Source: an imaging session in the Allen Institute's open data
# One familiar picture lets the VIP cells go

A mouse runs on a wheel while eight well-known photographs flash in front of it. For most of the hour, the VIP interneurons in one patch of its primary visual cortex are nearly quiet. Then one particular photograph comes round, and over a few seconds almost all of them become active together. They stay active while that photograph repeats and subside when it is replaced. Of 26 cells in the patch, 24 favour this same picture.

It looks like a shared preference, but it is probably better read as a shared escape. On average these cells are more active still in front of a blank grey screen. All eight pictures push them down, and the favourite is the one that does so most weakly. A second group of VIP cells, in the neighbouring visual area, has the same favourite but ranks the other pictures differently. In this mouse, the VIP population is strongly governed by which scene has been on the screen for the past few seconds.

## The circuit and the experiment

VIP cells, named for the vasoactive intestinal peptide they make, are inhibitory neurons that mainly inhibit other inhibitory neurons. Their chief targets are somatostatin (SST) cells, which restrain the excitatory pyramidal cells and also inhibit VIP cells in return. When VIP cells gain the upper hand, pyramidal cells are thought to be freed to respond more strongly.

Other work has shown that VIP cells are active during running, respond to faint patterns and are suppressed by high-contrast ones, while SST cells prefer high contrast (Millman et al., 2020, eLife). Experience matters too. Novel photographs excite VIP cells, whereas familiar ones suppress them and leave them to ramp up between presentations (Garrett et al., 2020, eLife).

The mouse here was a six-month-old male from the Allen Institute's Visual Behavior project. It had met these eight pictures in 48 earlier sessions, learning to lick for water when the picture changed. This was its first passive session with them, with no reward on offer. A picture appeared for a quarter of a second every 0.75 seconds and repeated for a block of typically nine seconds before another took over. The hour held 355 changes and 209 randomly omitted flashes. Five minutes of grey came before and after, followed by ten showings of a 30-second film. The mouse ran for 85% of the hour, at about 41 cm/s.

Two-photon calcium imaging followed 64 VIP cell bodies nine times a second. Of these, 26 lay in primary visual cortex (V1), 71 and 152 µm deep, and 38 in the lateromedial area (LM), between 73 and 275 µm. Activity is given as a percentage of the grey-screen level: 0% is the cells' quiet baseline and 100% is their average calcium signal during the two grey periods. This reference is approximate, because the cells' brightness drifted over the session. The pictures are lettered A to H in order of V1 activity. Picture A is im062 in the Allen collection.

## Every picture suppresses, by its own amount

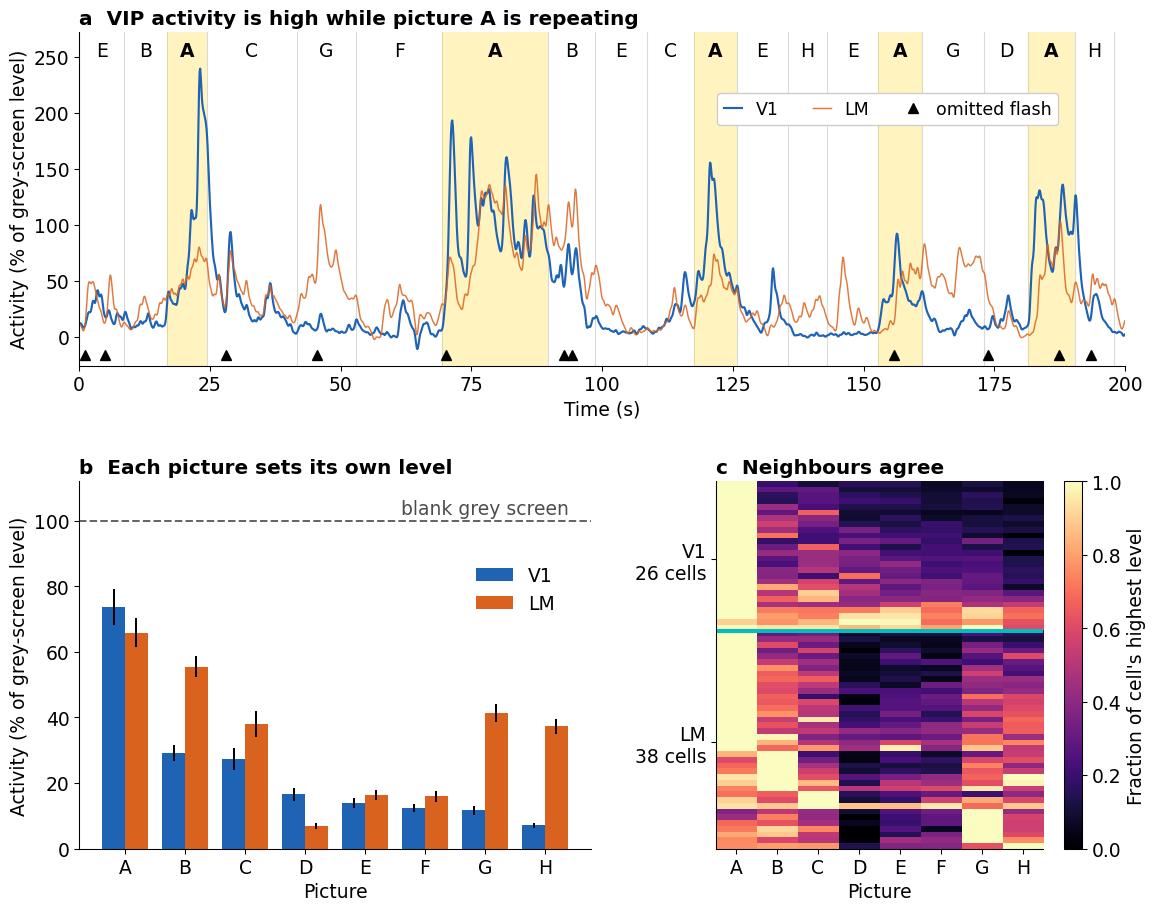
Over the hour of pictures, VIP activity averaged 26% of the grey-screen level in V1 and 37% in LM. Of the 64 cells, 53 were more active in both grey periods than in the adjoining five minutes of pictures.

Those averages hide a roughly tenfold range (panel b). Once a block was under way, V1 stood at 74% with picture A, just under 30% with B and C, and between 7% and 17% with the other five. Late in a block, with the mouse running, A left V1 about as active as the closing grey period did. Picture A made up an eighth of the blocks but supplied 30 of the 36 in which V1 was most active. The pattern across pictures was almost identical in the two half-hours (correlation 0.99), and 22 V1 cells put A first in both. Across the two areas, 62 of 64 cells distinguished among the pictures beyond chance.

The picture predicted 55% of the block-to-block variation in V1 activity and 49% in LM. In this almost constantly running mouse, speed, pupil size, elapsed time and brain movement together predicted 2% or less. The glow of surrounding tissue varied only a twentieth as much as the cell bodies did.

Even picture A did not excite the V1 population when it appeared. Its flashes pushed activity down in 41 of its 45 blocks, and the gains came in the grey gaps. The likely mechanism is that each picture recruits a different amount of local inhibition, plausibly from SST cells, and that A recruits too little to last through the gap. Weak inhibition may not be the whole story, since 13 cells exceeded their own grey-screen level with their best picture, and a delayed excitation after each flash would look similar.

## Neighbours agree more than the two areas do

Agreement within an area extended to dislikes (panel c above). Among the picture-sensitive cells, 20 of 25 in V1 were quietest with picture H, and 27 of 37 in LM were quietest with picture D. Both areas were most active with A, but further down the list they parted company. Picture H held V1 to 7% while leaving LM at 37%. Picture D held LM to 7% and V1 to 17%. LM was also more varied: 21 cells favoured A, seven B and six G. At depths matching the V1 sample, only 13 of 27 LM cells favoured A.

Spontaneous fluctuations followed the same boundary. With the effects of picture, running and pupil set aside, the typical correlation between two cells at different depths was 0.20 within V1 and 0.14 within LM. Between the areas it was 0.07.

VIP cells therefore behaved as local teams, which a single brain-wide arousal signal cannot explain. Each team probably draws on a common pool of nearby excitatory and SST cells. One guess is that the two patches look at different parts of the scene, and that picture A happens to offer little contrast where the V1 patch looks. Neither the pictures nor the cells' receptive fields were available to test this. The difference may be one between two places on the visual map, and need not be a general difference between V1 and LM.

## A missing flash lets the rise continue

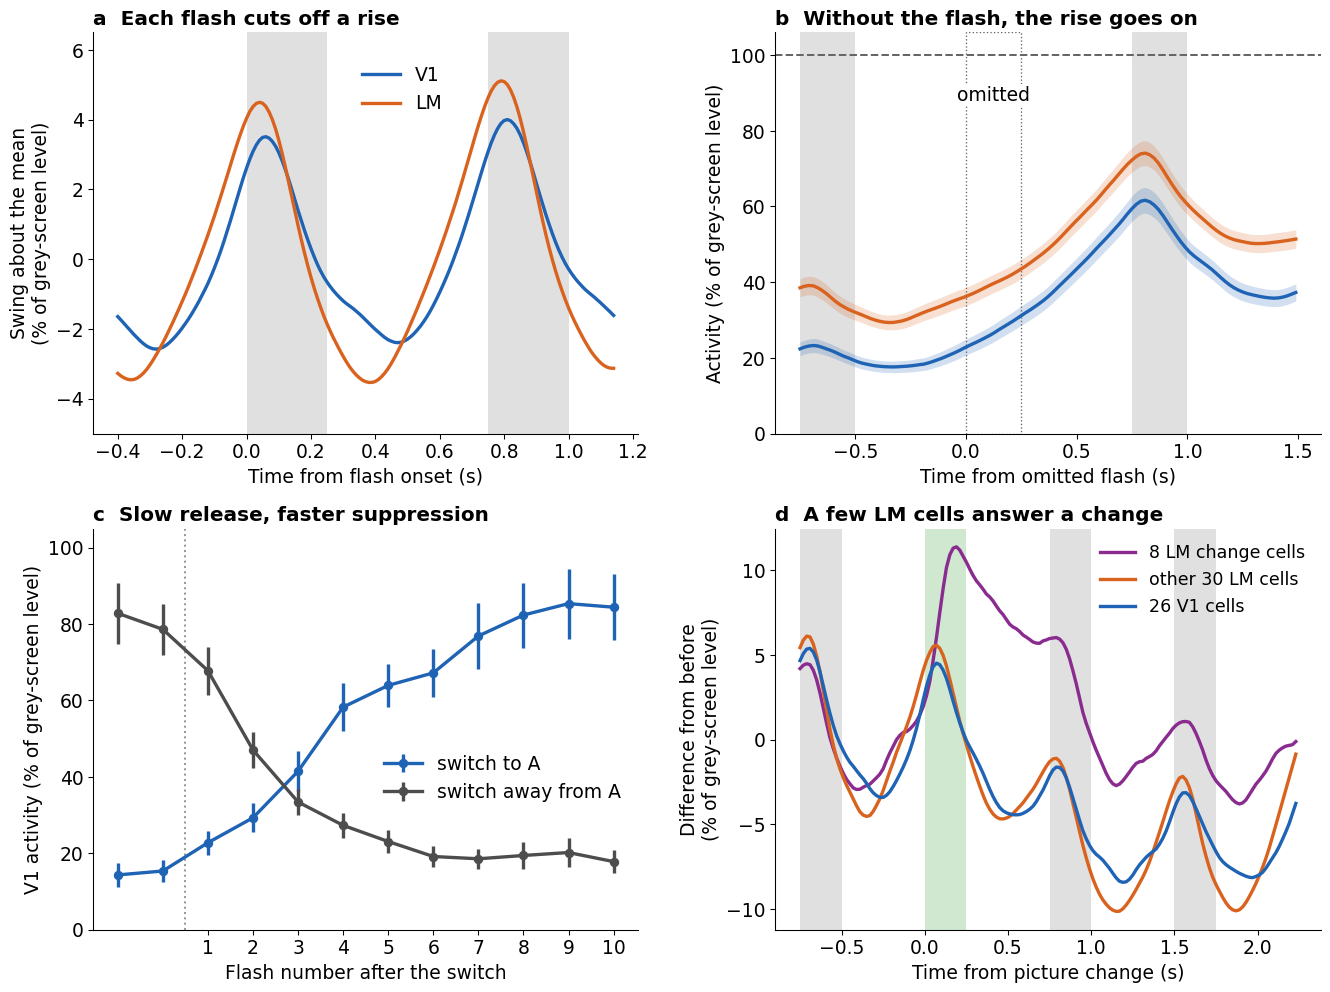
Within each cycle, activity rose through the grey gap, peaked about 50 ms after the next picture appeared, and fell (panel a; shaded bars are flashes). The fall was reliable in 55 of 64 cells, and no cell showed a reliable rise over the same interval. LM began to recover first, about 0.39 seconds after flash onset against 0.48 in V1, and its whole cycle led by about 44 ms on average. The lead was not a fixed delay between the areas. It was about 10 ms with picture A and 90 to 100 ms with B and H, which suppressed V1 much more than LM. Individual cells kept their order from one set of blocks to another (rank correlation 0.91), although differences in calcium handling could contribute to such small offsets.

When a flash was omitted, the rise carried on (panel b). It was reliable in 56 cells and ended in both areas 0.81 seconds after the missing flash was due, just after the next picture arrived. V1 climbed from 23% to 62% of the grey-screen level, and LM from 36% to 74%. The V1 peak ranged from 44% to 111% with the preceding picture, mainly because the starting levels differed: the climb itself was 30 to 45 points after every picture. This is the standard omission response, and here it needed no reward.

The simplest reading is continued recovery from suppression, because the rise began before the picture was due and showed no step at that moment. Electrical recordings in other mice led to a similar conclusion, that visual cortex ramps through an omission without marking it (Nitzan and Buzsáki, 2025, Science Advances). The rise here more than doubled its slope during the gap, however, and was still climbing steeply when the next picture cut it off. With only one flash rhythm, a rebound or an added effect of expectation cannot be excluded.

## Release takes several flashes

Picture A did not free the cells at once (panel c above). V1 stood at 23% after its first flash, 58% after its fourth and 82% after its eighth. The climb was half complete in about 2.2 seconds. The fall after A was replaced was half complete in about 1.1 seconds. LM showed a similar asymmetry. Nor was release guaranteed: in 9 of A's 45 blocks, V1 stayed within the usual range of the other pictures.

Changes in general tightened the suppression. Averaged over all pictures, activity at the second and third flashes of a new block was 31% lower in V1, and 19% lower in LM, than just before the change.

A plausible mechanism is adaptation. A fresh picture drives a rested set of pyramidal cells, which recruit strong inhibition. With repetition that drive weakens, and VIP cells recover further in each gap. Once active, they would suppress the SST cells that suppress them, which could turn a modest difference between pictures into a large one. This loop was not observed directly, and the slow, nonlinear calcium signal probably accounts for part of the build-up.

## A few LM cells answer a change

Eight cells broke the rule (panel d above; green marks the changed picture). When the picture changed, they gave a brief positive response that was half grown at 0.1 seconds and peaked near 0.2 seconds. It was small, about a tenth of their grey-screen level. The most responsive cells in one half of the changes responded again in the other half.

All eight lay in LM, where they made up 21% of the sample. None was in V1. From LM activity, a single change could be told from a repeat 67% of the time, whereas V1 gave 51%, no better than guessing. The response depended on which picture arrived, being largest for C, D and G and almost absent for E. Picture D was also the strongest lasting suppressor of LM, so the early excitation and later inhibition appear to be separate influences.

These cells may receive a fast, picture-selective excitatory input that outruns inhibition on a picture's first appearance and adapts away on repeats. Two cautions apply. The mouse slowed slightly at changes, and the response was about 40% smaller when its speed held steady. The area difference is also borderline at matched depths, with 5 of 27 LM cells against none of 26 in V1.

## Running amplifies what the picture allows

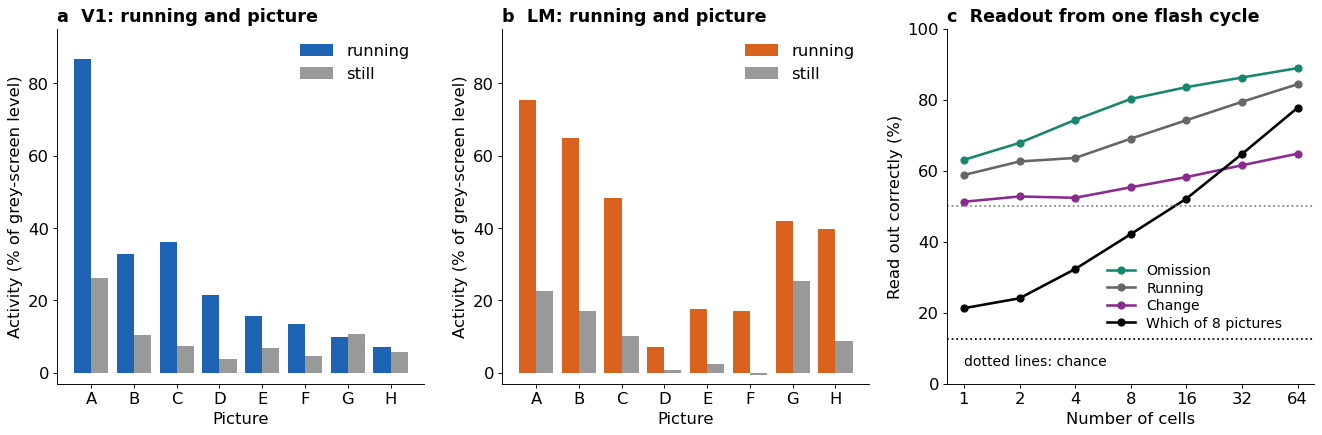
Running raised activity in 47 cells and lowered it in one. Averaged across pictures, V1 went from about 10% when the mouse was still to 28% when it ran, and LM from 11% to 39%. Yet the moment-to-moment correlation with speed was only 0.10 in V1 and 0.20 in LM.

One reason is that most of the effect came with moving at all, and faster running added little. Another is that running acted roughly as a multiplier, about threefold, on the level the picture allowed. With picture A, it lifted V1 from 26% to 87%. In LM it added about 50 points with picture A and only about 6 with picture D, which started near zero. The exceptions were G and H in V1, where the cells stayed near their baseline either way: with H, running moved them from 6% to 7%. The omission response was also larger during running, about twofold in V1 and two- to fourfold in LM. The mouse was rarely still, so these comparisons rest on only 169 stationary flashes and 31 stationary omissions, nearly all in the first half-hour.

Cholinergic axons in visual cortex are known to signal whether the animal is moving (Yogesh and Keller, 2024, eLife), and they are a likely source of the drive. That drive did not override strong visual suppression. Sustained high VIP activity during pictures generally took two conditions together: a moving animal and a permissive scene.

## A few dozen cells can name the picture

Cells that are suppressed by pictures still carry a good deal of information about them (panel c above). From one flash cycle, late enough in a block for the level to have developed, a single cell identified the picture 21% of the time in held-out stretches of the session, where chance is 12.5%. Eight cells reached 42%, sixteen 52% and all 64 reached 78%. Four V1 cells were enough to tell A from the rest with 82% accuracy.

This qualifies the idea of a uniform team. The average activity of each area, taken as two numbers, gave only 38%. Individual cells must therefore differ in consistent ways, presumably because each samples somewhat different local inputs. The information also arrived late: accuracy was 23% at a picture's first flash and 66% at its fifth. At the first flash, the lingering calcium signal still named the previous picture 73% of the time. It describes the recent scene much better than the one that has just appeared.

Among two-way questions, omissions were easiest, at 80% with eight cells and 89% with all 64. Running versus standing gave 69% and 84%. The picture change, the event the mouse had been trained to report, reached only 65% with every cell included.

## Suppression by a film took a minute to appear

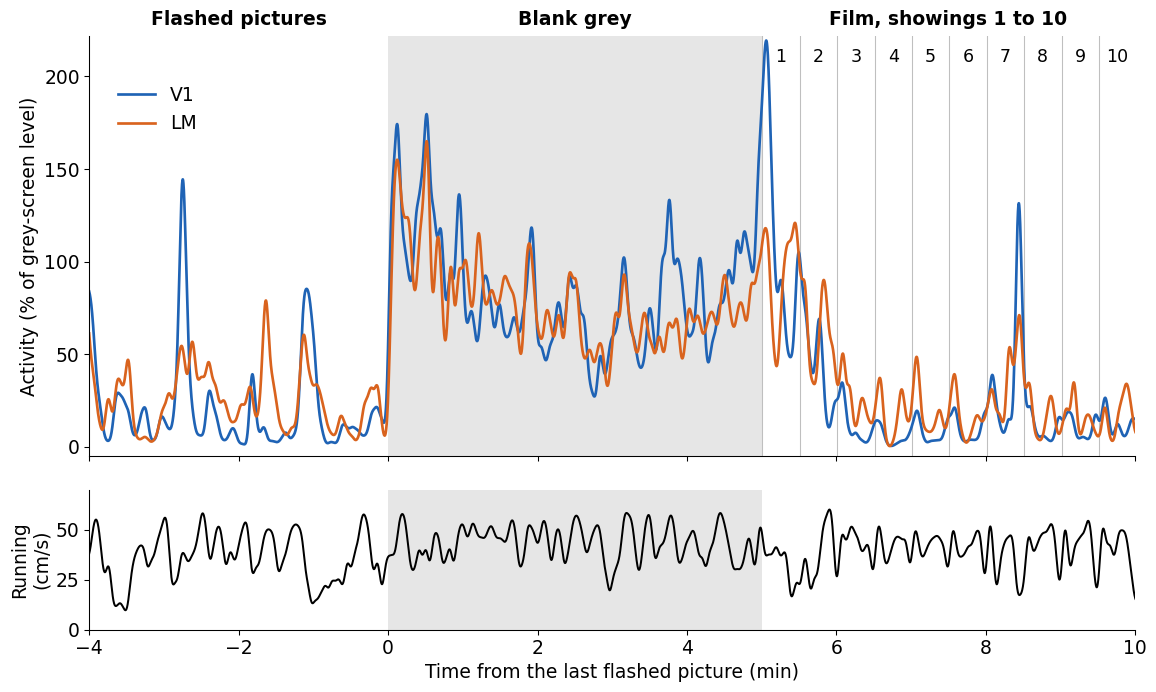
When the flashes ended, both areas rose to around or above the grey-screen level within two seconds. They overshot to more than 150%, then settled near 80% for the last four minutes of grey. Activity so lasting is hard to read as surprise at a missing picture.

The film then did something the still pictures had not. On its first showing it failed to suppress the cells, leaving V1 at 113% and LM at 95%. On the second they stood at 46% and 63%, and on the third at 12% and 25%. Of the 64 cells, 60 were more active on the first showing than on the last eight. Suppression broke down briefly on the seventh showing, when V1 exceeded 200% during a pause in running, although the mouse paused late in every showing.

The same frames thus had very different effects a minute apart, and the direction was opposite to the build-up under picture A. The cause is uncertain, because the film began only once and something seems to have roused the mouse just beforehand. In the last seconds of grey, its pupil grew by 15% in area and V1 surged to more than twice the grey-screen level. Running and pupil size did not fall along with the cells over the next minute, but a fading alerting signal remains possible, as does adaptation to continuous motion. SST cells in V1 are known to grow more active as a stimulus becomes familiar over days (Hayden et al., 2021, Journal of Neuroscience). A rapid version of that shift is another guess, though the mouse had probably seen this film in earlier sessions.

## What this suggests about the circuit

This session shows, in one mouse and two small patches, that VIP cells in a running animal are highly active when there is nothing to see. Familiar pictures hold them down to levels that vary about tenfold, are shared among neighbours and partly differ between patches. The gaps between flashes, the omissions and the favourite picture can all be understood as degrees of release from that hold.

If VIP cells disinhibit pyramidal cells, as other work indicates, then their share of the boost that running gives to visual cortex would be handed out locally. It would be large in patches where the scene has lately recruited little inhibition, and small elsewhere. Recording SST and VIP cells together would test this directly: in the V1 patch, SST cells should respond least to picture A and most to picture H.

